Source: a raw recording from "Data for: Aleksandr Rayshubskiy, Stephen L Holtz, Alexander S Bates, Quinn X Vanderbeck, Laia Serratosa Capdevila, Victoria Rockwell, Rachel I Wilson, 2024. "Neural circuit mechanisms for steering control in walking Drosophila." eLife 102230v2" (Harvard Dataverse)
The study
The authors study how neural circuits control steering in walking Drosophila. The deposit includes 177 volumetric two-photon trials of the central complex, from four experimental and four control flies.

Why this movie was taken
It is one trial of many (experimental fly 17, trial 2), not chosen for what it shows. File labels suggest GCaMP6f in E-PG compass neurons and the ATP-gated channel P2X2 in P-EN1 neurons, so that puffs (presumably ATP) could activate P-EN1; controls lack the P-EN1 driver. All of this is inferred. The fly is probably tethered on a ball; walking is not shown. Top: green is inferred GCaMP6f, magenta the red detector (source unknown). Bottom: green dF/F of the same field, black-red-yellow-white for 0 to 3.7, relative to each pixel's 20th percentile. 250 frames, 0.2421 s each, 0 to 60.5 s. Inferred puffs at 2.8, 24.6, 37.1 and 53.4 s; substance, dose and site are unrecorded. Each frame averages 3 volumes of 16 planes, so depths overlap. Smoothed, no motion correction: brain movement can alter dF/F. Neuropil, orientation and pixel size are not given.

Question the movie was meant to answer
Does the green signal change over the trial, where in the field, and is any change related in time to the puffs?

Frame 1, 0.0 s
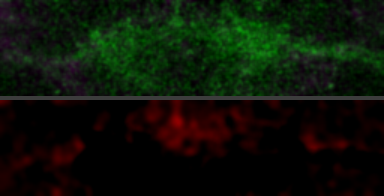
The cells reporting here are probably E-PG compass neurons expressing GCaMP6f, so brightness follows their intracellular calcium and, indirectly, their firing. In other work, E-PG dendrites tile the ring-shaped ellipsoid body, and one local bump of activity there tracks the fly's heading. Their axons carry this signal to the protocerebral bridge and to the gall. P-EN1 neurons receive it in the bridge and, driven by turning, return it to the ellipsoid body shifted by about one sector, which moves the bump. If P-EN1 here carries P2X2, a puff of ATP should open that cation channel, depolarize P-EN1 and, through its synapses, excite or relocate E-PG activity.

No inferred puff has yet occurred, so this is the resting network. E-PG processes form a broad arch, with resting GCaMP strongest in two shoulders and a thin process running out to one side; the neuropil cannot be assigned securely. Calcium is only modestly above each pixel's own baseline, in a diffuse midline patch and weaker patches to either side, while the brighter shoulders sit near theirs. Raw brightness there therefore probably reflects neurite density and resting calcium. The midline patch could be a weak bump, but a single noisy, depth-blended frame cannot establish that.

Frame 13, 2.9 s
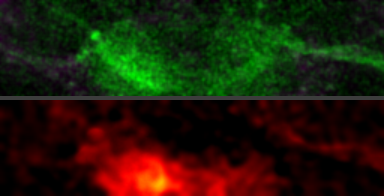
The E-PG network holds one bump of activity on one flank, then spreads it abruptly around the first inferred puff. Calcium rises in one shoulder by 0.5 s, slides down that flank until about 1.9 s, and then stays there through 2.7 s. This path around a dim centre makes the ellipsoid body more likely. The tissue is still settling until about 0.7 s, so the step from the midline patch to the shoulder is less secure than the slide that follows. Turning-driven P-EN input could produce the slide, though walking is not shown.

The steepest change is a single step between 2.7 and 2.9 s. Peak dF/F low on the flank goes from about 1.3 to 2.1, mean dF/F across the lower midline rises from 0.4 to 1.0, and the flank's upper part fades. The 2.9 s frame is the first after the puff at 2.8 s, so P2X2-driven P-EN1 excitation could have begun to contribute. Because the bump had paused for about 0.8 s, simple continuation of its earlier drift is less likely, but one frame cannot exclude a turn that began at that moment.

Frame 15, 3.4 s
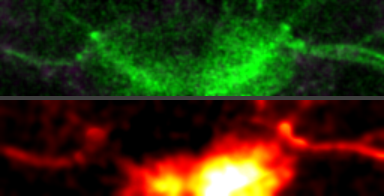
Within about 0.6 s of the inferred puff, the E-PG population has shifted its strongest activity across the lower midline to the opposite flank. Mean calcium there climbs from about 0.6 at 2.9 s to a peak beyond the 3.7 dF/F ceiling by 3.4 s, much faster than the earlier slide. At 3.2 s both flanks are active, with a weaker gap between them. The new side then dominates while the first flank's upper part fades, leaving a smaller peak near the midline.

This timing fits P2X2-driven P-EN1 neurons exciting E-PG cells at a new site; in other work, activating P-EN neurons excites E-PG neurons [PMC5440168]. The two peaks suggest a new bump outcompeting the old, probably through ring-wide inhibition, but a fast turn blurred by GCaMP6f decay could look similar.

Thin neurites and swellings on both sides also brighten, while the tissue holds its position. They are therefore probably E-PG processes sharing the calcium rise, and a focus shift would not easily explain the reversal between flanks.

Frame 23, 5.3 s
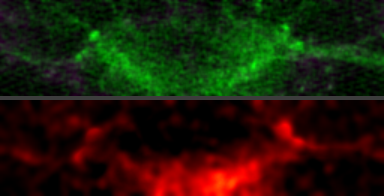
The E-PG population holds its strong activity on the new flank for about a second, then loses most of it without moving the bump elsewhere. Calcium there is broadest at 3.6 s, stays above the dF/F ceiling through 4.4 s, then falls to roughly 1.5 by 5.3 s, leaving a weak band across the lower midline. GCaMP6f decay after one brief burst would probably be faster than this plateau, so firing was likely sustained, perhaps while ATP kept P2X2 open in P-EN1. Fading in place fits that extra drive ending as ATP clears. Less walking, or a bump partly beyond the cropped lower edge, could look similar.

The smaller peak across the midline survives to 4.4 s, so the competition I suggested earlier was not a rapid, complete takeover.

Neurite swellings beside the active flank and a thin process on the other side brighten most around 3.6 to 4.6 s, after the ring rather than with the puff, then dim with the lower arch. The tissue does not shift, so both the brightening and the decline are more probably calcium in active E-PG neurites than refocusing.

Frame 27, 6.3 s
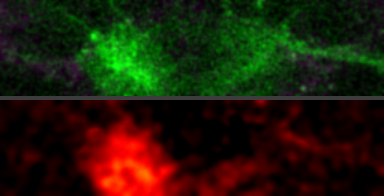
The E-PG network has rebuilt a strong bump on the flank that was active before the puff, opposite the one that dominated afterward. Calcium first keeps fading on the post-puff side, leaving only a weak band across the lower midline by 5.8 s. The other flank then brightens diffusely at 6.1 s and climbs to a dF/F of about 1.7 by 6.3 s, while the old side keeps only a weak trace.

With no inferred puff for 3.5 s, this rise is probably not direct P2X2 drive. The compass may be returning to its heading-driven position as visual or self-motion input regains control, or the fly may have started turning, with ordinary P-EN input moving the bump. The new peak grows in place without a clear travelling peak before it, which favours a jump, but a path through the cropped lower edge would be missed.

Raw GCaMP also rises through this flank while nearby swellings do not, so refocusing alone is an unlikely cause.

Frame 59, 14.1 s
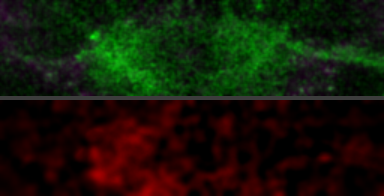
The E-PG network settles into a weaker bump that twice gives way for a moment without an inferred puff. Calcium on the same flank drops from a dF/F of about 1.7 to about 1 by 7.5 s and is almost gone from 8.0 to 8.5 s. By 8.7 to 9.0 s the bump is back in place, and it then persists to about 11.9 s. Firing probably lapsed and resumed, with heading input or weak residual activity favouring the same site. The later hold outlasts GCaMP6f decay, so recurrent excitation with E-PG partners probably sustains it. In other work bump amplitude varies with turning speed [PMC5440168], so a quieter fly is one possible cause of the weakness.

At 12.9 s, for about one frame, activity lies low on the opposite flank with a weaker extension across the lower midline, and raw GCaMP shifts with it. By 13.4 s a modest bump is back on the first flank, and it weakens by 14.1 s. Neurites and swellings keep their positions, which argues against brain movement. A small turn and its reversal, or drift of a weak bump, could explain the excursion.

Switching flanks is therefore not by itself evidence of P2X2 drive; the post-puff response at 3.4 s stands out more for its amplitude and plateau.

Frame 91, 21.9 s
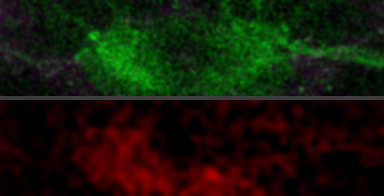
The E-PG bump nearly collapses, rebuilds on the flank it last occupied, then gives way to activity across the lower midline, all before the second inferred puff. By 15.3 s calcium is weak and scattered, and at 18.0 and 19.2 s only faint patches remain on that flank and the opposite shoulder. From 19.9 s the original flank rises again, peaking near a dF/F of 1.2 at 20.4 s, with raw GCaMP rising too. By 20.9 s it has lost most of this, and a weak peak low on the opposite flank reaches about 1.1 by 21.4 to 21.6 s. By 21.9 s weak activity straddles the lower midline, leaning back toward the first flank.

Recurrent excitation may be too weak to hold a sharp bump while the fly is quiet, and renewed walking or visual drive could restore it; neither is visible here. The quick change of flank shows that the low opposite site can be reached, weakly, without a puff, through small turns or drift.

The bright rim and side process at 16.8 s are brain movement: the tissue jumps upward by about 8% of the field height at 16.5 s and relaxes by about 18 s, so I do not read them as firing. The network thus approaches the next puff with only weak, unstable activity low in the ring.

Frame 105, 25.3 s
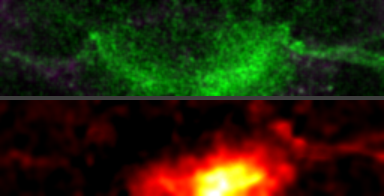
The E-PG population jumps to a strong bump low on the opposite flank within about half a second of the second inferred puff, repeating the first response from a much quieter start. The earlier spread across the lower midline did not become a sustained shift: activity flickered there at a peak dF/F near 1 or less, and by 24.8 s a small peak sat high on the first flank. By 25.0 s calcium low on the opposite side already peaks near 2.5, and by 25.3 s it reaches the ceiling, with a weaker lobe on the first flank's lower end.

Without a steady approach beforehand, this response is harder to explain as continued drift. The recurring site and timing strengthen the case for P2X2-driven P-EN1 input to a particular set of E-PG cells, although a puff-evoked turn remains possible. The first flank's upper peak disappears within one frame, and raw GCaMP there falls to slightly below its usual quiet level, which fits ring-wide inhibition.

A nearby swelling and the thin neurites brighten with the burst while the tissue stays in place, so displacement by the puff is a poor explanation for either the upper-flank dimming or the jump.

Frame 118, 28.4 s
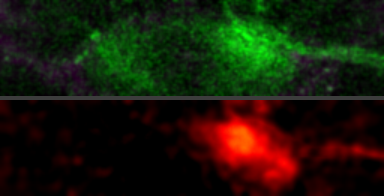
The second puff response recruits E-PG cells on both sides of the lower midline, swings briefly to the first flank, then resolves into one bump that climbs the puff-side flank. Calcium on the puff side stays beyond the dF/F ceiling at 25.8 s, and by 26.2 s the first flank's lower end reaches it too. At 26.5 s the first-flank lobe is the stronger, with a mean of about 2.5 against 1.7. The lobes are nearly equal at 26.7 s, the puff side leads again by 27.0 s, and only its lobe remains by 27.5 s. Broad P2X2-driven P-EN1 excitation could briefly overwhelm the ring's competition, leaving two sites to seesaw until inhibition restores a single winner as ATP clears. This weakens my claim that the puff drives one particular set of E-PG cells.

The surviving bump moves steadily up the flank as it fades to about 1 by 27.9 s, then regrows on the upper flank to about 1.7 by 28.4 s, rather than switching flanks as after the first puff. Turning-driven P-EN input or returning heading cues could move it. Thin neurites and swellings dim with the lower arch while the tissue holds its position, so the loss there is probably calcium rather than refocusing.

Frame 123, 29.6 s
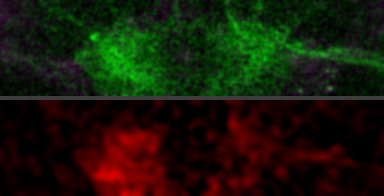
The E-PG network now hands its bump back to the first flank, about 5 s after the second puff, much as it did about 3.5 s after the first. Calcium on the puff-side flank peaks near a dF/F of 2 at 28.7 s, then falls quickly and spreads down the flank by 29.2 s. Both flanks are weakly active at 29.4 s, and by 29.6 s the first flank leads at about 1 while the other is nearly back to baseline. The switch I said was missing after this puff was therefore only delayed.

The first flank brightens over its whole height while the lower midline stays at a mean of only 0.1 to 0.2. This favours fading at one site while another wins, although a slide partly beyond the crop remains possible. Turning-driven P-EN input or restored heading cues could cause either, and GCaMP6f decay would prolong the overlap. Recovery to the same flank fits a persistent heading reference, although the fly's heading is unknown. The tissue holds its position, and refocusing would poorly explain the opposite changes in the two flanks.

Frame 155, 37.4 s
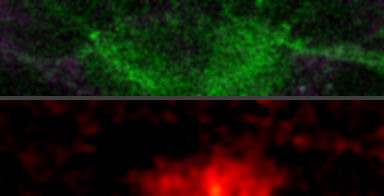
The E-PG network lets its bump weaken and wander between puffs, then abruptly builds strong activity low in the ring around the third. The first-flank bump fades by 30.9 s to weak activity along the upper arch. A small bump, peaking near a dF/F of 1.3, then sits at the upper midline from about 31.8 to 34.5 s, flickering in strength. At 34.7 s activity is suddenly back low on the first flank, and by 35.0 s it fills that flank weakly. The long stay at the upper midline weakens my claim that recovery to the first flank shows a persistent heading reference. The brain then jumps upward at 35.2 s and settles by about 36.9 s, so rim-like signal in that period is movement rather than firing.

By 36.2 s only scattered signal remains, so no strong bump is seen leading into the response. At 37.4 s, about 0.3 s after the puff, calcium spans the lower midline and peaks near 1.7 on its puff side. The recurring site supports P2X2-driven P-EN1 input, though a puff-evoked turn remains possible.

Raw GCaMP in the first flank's upper part falls about 15% below its usual quiet level, and the flank thins to an oblique band. The tissue is nearly back in place by then, so inhibition or lost excitation of these E-PG cells is likelier than movement.

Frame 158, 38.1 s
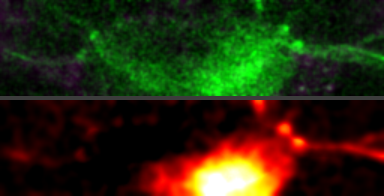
The E-PG population concentrates its third puff response into one strong bump on the puff side of the lower midline. Calcium there climbs from a dF/F near 1.7 to about 3 by 37.7 s, passes the ceiling by 37.9 s and holds at 38.1 s, while activity spreads a little up that flank. Raw GCaMP brightens with it, so this is not just a low-baseline effect. The fast rise, within about a second of the puff, fits P2X2-driven P-EN1 excitation, probably amplified by recurrent E-PG loops, though a puff-evoked turn remains possible.

The first flank's lower end stays a weak shoulder, with no second equal lobe so far, unlike after the second puff. Raw GCaMP in its upper part sinks to about 25% below its usual quiet level while the tissue stays in place, which favours inhibition or lost drive over movement.

Swellings and a thin process beside the active flank also brighten, and a thin process on the opposite side follows the lower-midline rise, so active E-PG neurites probably share the calcium rise.

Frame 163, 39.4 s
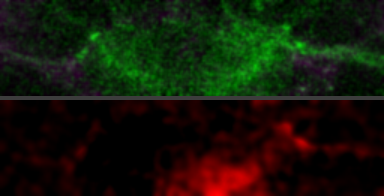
The E-PG population loses its third puff response quickly and in place. Calcium low on the puff side of the midline stays above the dF/F ceiling until 38.4 s, then falls to roughly 2.5 by 38.9 s and near 1 by 39.4 s, while raw GCaMP there drops until the two flanks look similar. Its half-time is close to 0.5 s, slower than the first-flank lobe's decline after the second puff, which took about 0.3 s to halve. GCaMP6f could therefore have reported a faster stop, and E-PG firing probably tapered as ATP cleared and P2X2 drive to P-EN1 waned. The plateau was shorter than after the first puff, perhaps because less ATP arrived.

The weak shoulder across the midline fades too, and no bump has yet replaced the old one. The first flank's upper part stays about 20% below its usual quiet level even as its supposed competitor collapses, so lost excitation may explain its silence as well as lingering inhibition does.

Swellings and thin processes dim together while the tissue holds its position, as expected if they share the falling calcium.

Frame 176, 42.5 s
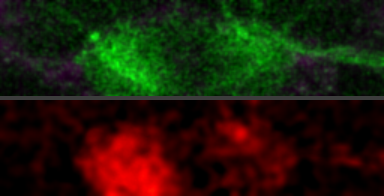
The E-PG network goes almost silent after the third puff, then rebuilds activity on the puff-side flank and passes it to the first flank, as after the earlier puffs. Residual puff-side calcium fades to near baseline by 40.8 s, and no bump replaces it within view. The first flank stays about 20% below its usual quiet level until 41.3 s, so inhibition or lost drive outlasts the burst by more than 2 s, though a bump below the crop would be missed.

From 41.1 s E-PG cells low on the puff side brighten, and by 41.5 s the peak has climbed to that flank's upper part at a dF/F near 1, with weaker activity across the lower midline. At 41.8 s a second site grows low on the first flank. By 42.0 s it leads at about 1.4, and by 42.5 s it extends upward while a puff-side remnant persists. The main peak climbed away from the lower arch before the first flank lit, so this looks more like a hand-off between two coexisting sites than one bump sliding under the ring, although the weak lower-midline activity links them. Raw GCaMP follows both rises while neurites stay in place, so movement is an unlikely cause.

The handover, about 5 s after the puff, repeats the second response's sequence and partly restores support for a preferred heading reference, which I had weakened earlier.

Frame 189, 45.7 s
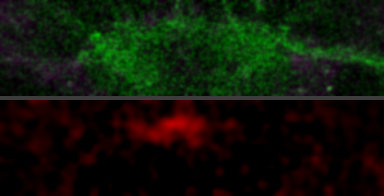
The E-PG bump strengthens on the first flank, then travels over the upper arch to the midline, with no inferred puff since 37.1 s. The remaining puff-side calcium is gone by 43.0 s, so one bump is left, strongest low on the flank. It fills the flank at 43.5 s with peaks near a dF/F of 2, then shifts upward and extends along the arch by 44.0 to 44.2 s. It pauses there for about a second as it weakens, and by 45.7 s only a weak bump near 0.8 remains, at the upper midline. Raw GCaMP follows this path while neurites largely keep their positions, so the shift is probably calcium.

Unlike the earlier hand-off between flanks, this is a continuous path, which fits a turn acting through ordinary P-EN input, although a weak bump could also drift. A similar departure to the upper midline followed the second puff, so I again weaken the claim of a preferred heading: the first flank may simply be a waypoint. Amplitude falls along the way, perhaps because walking or visual drive wanes.

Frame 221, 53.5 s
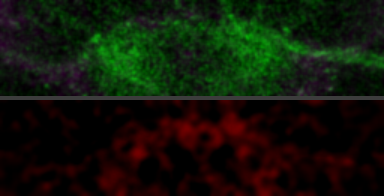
The E-PG network stays in a low-activity state, with only a weak bump that appears, disperses and reforms before the fourth inferred puff. The upper-midline bump fades by 46.9 s. Calcium then appears weakly on the first flank at 47.9 s and on the puff-side shoulder at 48.4 s, while the tissue holds its position, so this is probably weak activity moving between sites.

By 50.8 s a modest peak is back at the upper midline, and it strengthens to a dF/F of about 1.6 to 1.8 at 51.5 to 51.8 s. By 52.2 s it has weakened and extends toward the first flank, and by 53.0 to 53.2 s weak activity lies on the puff-side upper arch instead. Movement in both directions suggests drift of a poorly anchored bump or small opposing turns rather than sustained turning. Weak recurrent excitation in a quiet fly could explain the low amplitude.

At 53.5 s, in the frame that brackets the puff, faint calcium is scattered along the arch and both flanks, with no strong low bump yet. Earlier responses took up to about half a second to appear, so this does not count as a failure.

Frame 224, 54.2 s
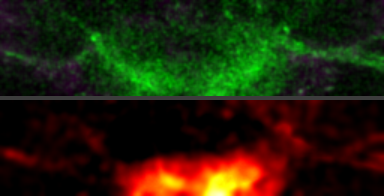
The E-PG population answers the fourth inferred puff with a broad burst low in the ring, on both sides of the midline. The weak arch activity is mostly gone by 53.7 s, with only faint signal near the lower edge. Two low lobes appear by 53.9 s, peaking near a dF/F of 2.5, and by 54.2 s they merge into a band, approaching the dF/F ceiling on the puff side and about 2.5 to 3 on the first flank's lower end.

A rise that starts within about half a second, from a near-silent network and at the same site for the fourth time, strengthens the case for P2X2-driven P-EN1 input over chance bump drift, though a puff-evoked turn is not excluded. Two lobes recall the second response, so strong drive may again briefly outrun the ring's competition.

The arch fades before the low burst is evident, so early inhibition is possible. As the burst grows, raw GCaMP in the first flank's upper part falls to about 20% below its usual quiet level and the flank thins to an oblique band. The tissue holds its position, so this loss is likelier to be reduced E-PG activity than displacement.

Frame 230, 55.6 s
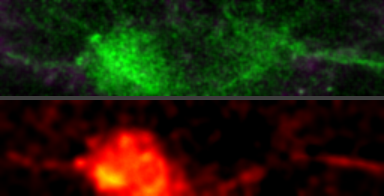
The E-PG network sustains its fourth puff response for about a second, then resolves the two lobes in favour of the first flank. Puff-side calcium passes the dF/F ceiling at 54.4 and 54.7 s, but the lobes are nearly equal by 55.2 s. The puff-side lobe then collapses, while activity climbs the first flank and fills it by 55.6 s at about 1.5, with a peak near 2. Raw GCaMP shifts with it.

Fading P2X2-driven P-EN1 input probably lets ring inhibition restore a single bump; after the second puff, the opposite lobe won. This activity extends from the existing lobe, which suggests movement along the ring, perhaps turning-driven, rather than a distant jump. The handover comes about 2 s after the puff with no silent gap, so the roughly 5 s delay I noted earlier is not fixed.

The first flank's upper part, which had sat below its quiet level, doubles in raw GCaMP between 55.2 and 55.6 s, so its oblique band broadens because these E-PG cells become active. Neurites hold their position, and refocusing would poorly explain the opposite changes in the two flanks.

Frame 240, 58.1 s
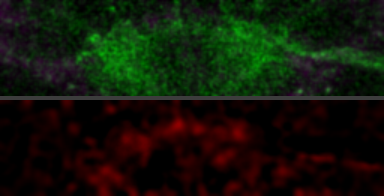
The E-PG network lets its first-flank bump die down mostly in place, leaving only weak activity over the upper arch about 5 s after the fourth puff. Calcium on that flank falls from about 1.5 at 55.6 s to near 1 by 56.4 s, holds until 56.9 s, then drops to about 0.5 by 57.3 s. That pause is longer than passive GCaMP6f decay would give, so E-PG firing probably persisted at a lower rate, supported by recurrent excitation, before failing.

By 57.6 s faint calcium lies along the upper arch, and by 58.1 s it reaches across the upper midline to the puff-side shoulder, where raw GCaMP also rises slightly. Weak activity appeared at the upper midline after the second and third responses too, so the first flank again looks like a waypoint. At roughly 0.5, however, this is barely above noise and could be a drifting bump or diffuse low firing. A quiet fly would fit, but walking is not shown.

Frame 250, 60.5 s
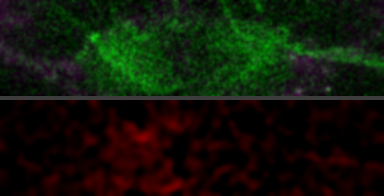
The E-PG network gathers its faint arch activity into one weak bump that travels down the upper puff-side flank, then disperses. Calcium concentrates at the upper midline by 58.6 to 58.8 s and fills the puff-side flank at a dF/F near 0.8 by 59.3 s, with raw GCaMP rising there too. This path favours a drifting bump over the diffuse firing I allowed at 58.1 s. Small turns acting through ordinary P-EN input, or drift of a poorly anchored bump, could move it.

The bump's peak roughly halves between 59.8 and 60.0 s, about as fast as the quickest declines earlier in the trial, so firing may simply have stopped. By 60.5 s weak signal lies on the first flank, but it is barely above noise and I do not count a handover.

The trial thus ends with E-PG activity far below the four strong, low-ring responses. Their consistent timing supports P2X2-driven P-EN1 input; within this trial, the tissue barely moves at the puffs, but puff-evoked turning cannot be excluded because walking is not shown.

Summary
The E-PG neurons, inferred from file labels, probably act as the fly's compass. In other work, recurrent excitation and ring-wide inhibition keep one activity bump in the ellipsoid body, and P-EN input moves it when the fly turns. Here GCaMP6f shows a bump-like patch around a dim centre, usually at a dF/F of 0.5 to 2. It slid down one flank from 0.5 to 1.9 s and paused there until the first puff. It occupied the same flank from 6.3 to 11.9 s apart from a gap near 8.2 s, nearly vanished by 18 s, sat at the upper midline from 31.8 to 34.5 s, and travelled from flank to upper midline at 43.5 to 45.7 s.

Each inferred puff was followed within about half a second by rising calcium low in the ring, which reached the 3.7 ceiling (by 3.4, 25.3, 37.9 and 54.4 s). These bursts sometimes formed two lobes, then resolved or faded over roughly 1 to 3 s. Meanwhile the first flank's upper part fell below its usual quiet level, most clearly from 37.4 to 41.3 s. Activity later returned to the first flank each time, and the trial ended with weak, scattered signal.

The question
Yes, E-PG calcium changes, and its largest changes follow the puffs, in the low ring: at 3.2 to 4.4 s, 25.0 to 26.7 s, 37.4 to 38.6 s and 53.9 to 55.2 s. The second to fourth are clearest because they rose from weak activity. Shifting the puff times at random rarely gave so large a low-ring rise (p about 0.01).

Weaker flank and arch changes (12.9, 20.9, 45.7, 51.5, 59.3 s) lack an immediate puff. Tissue movement is a poor explanation for the bursts: the brain jumped at 16.5 and 35.5 s, without a burst, and barely moved at the puffs. In one trial from a no-driver control fly, seven puffs gave no consistent low-ring rise. Single trials from two other P2X2 flies did show one, and a trial from a third did not. This supports P2X2-driven P-EN1 input but does not prove it: one control trial is few, walking is unseen, puff site and dose are unrecorded, and the lower ring may be cropped.

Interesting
1. The strongest E-PG response recurs low in the ring, favouring the puff side at its peak, whatever the prior bump position. ATP may reach a particular P-EN1 subset best, which would also fit its absence in one other P2X2 trial. Recurrence is fairly certain, the cause is not; move the pipette, image P-EN1 and compare more controls.

2. Two lobes coexist after the second and fourth puffs. After the second, the lead swings to the first flank at 26.5 s and back to the puff side by 27.0 s; after the fourth, the first flank wins. Strong drive may briefly overwhelm ring inhibition, with heading input or residual activity biasing the winner. Moderate confidence, since depths overlap and the ring may be cropped; vary ATP dose and visual heading, image the full ring and silence inhibitory ring neurons.

3. The bump reaches the first flank about 3.5, 5, 5 and 2 s after the puffs, but then often leaves. This could be heading recovery, a rebound turn or a waypoint in ongoing drift. Low confidence with four events; record ball rotation and compare the bump with a visual landmark, in darkness and in controls.

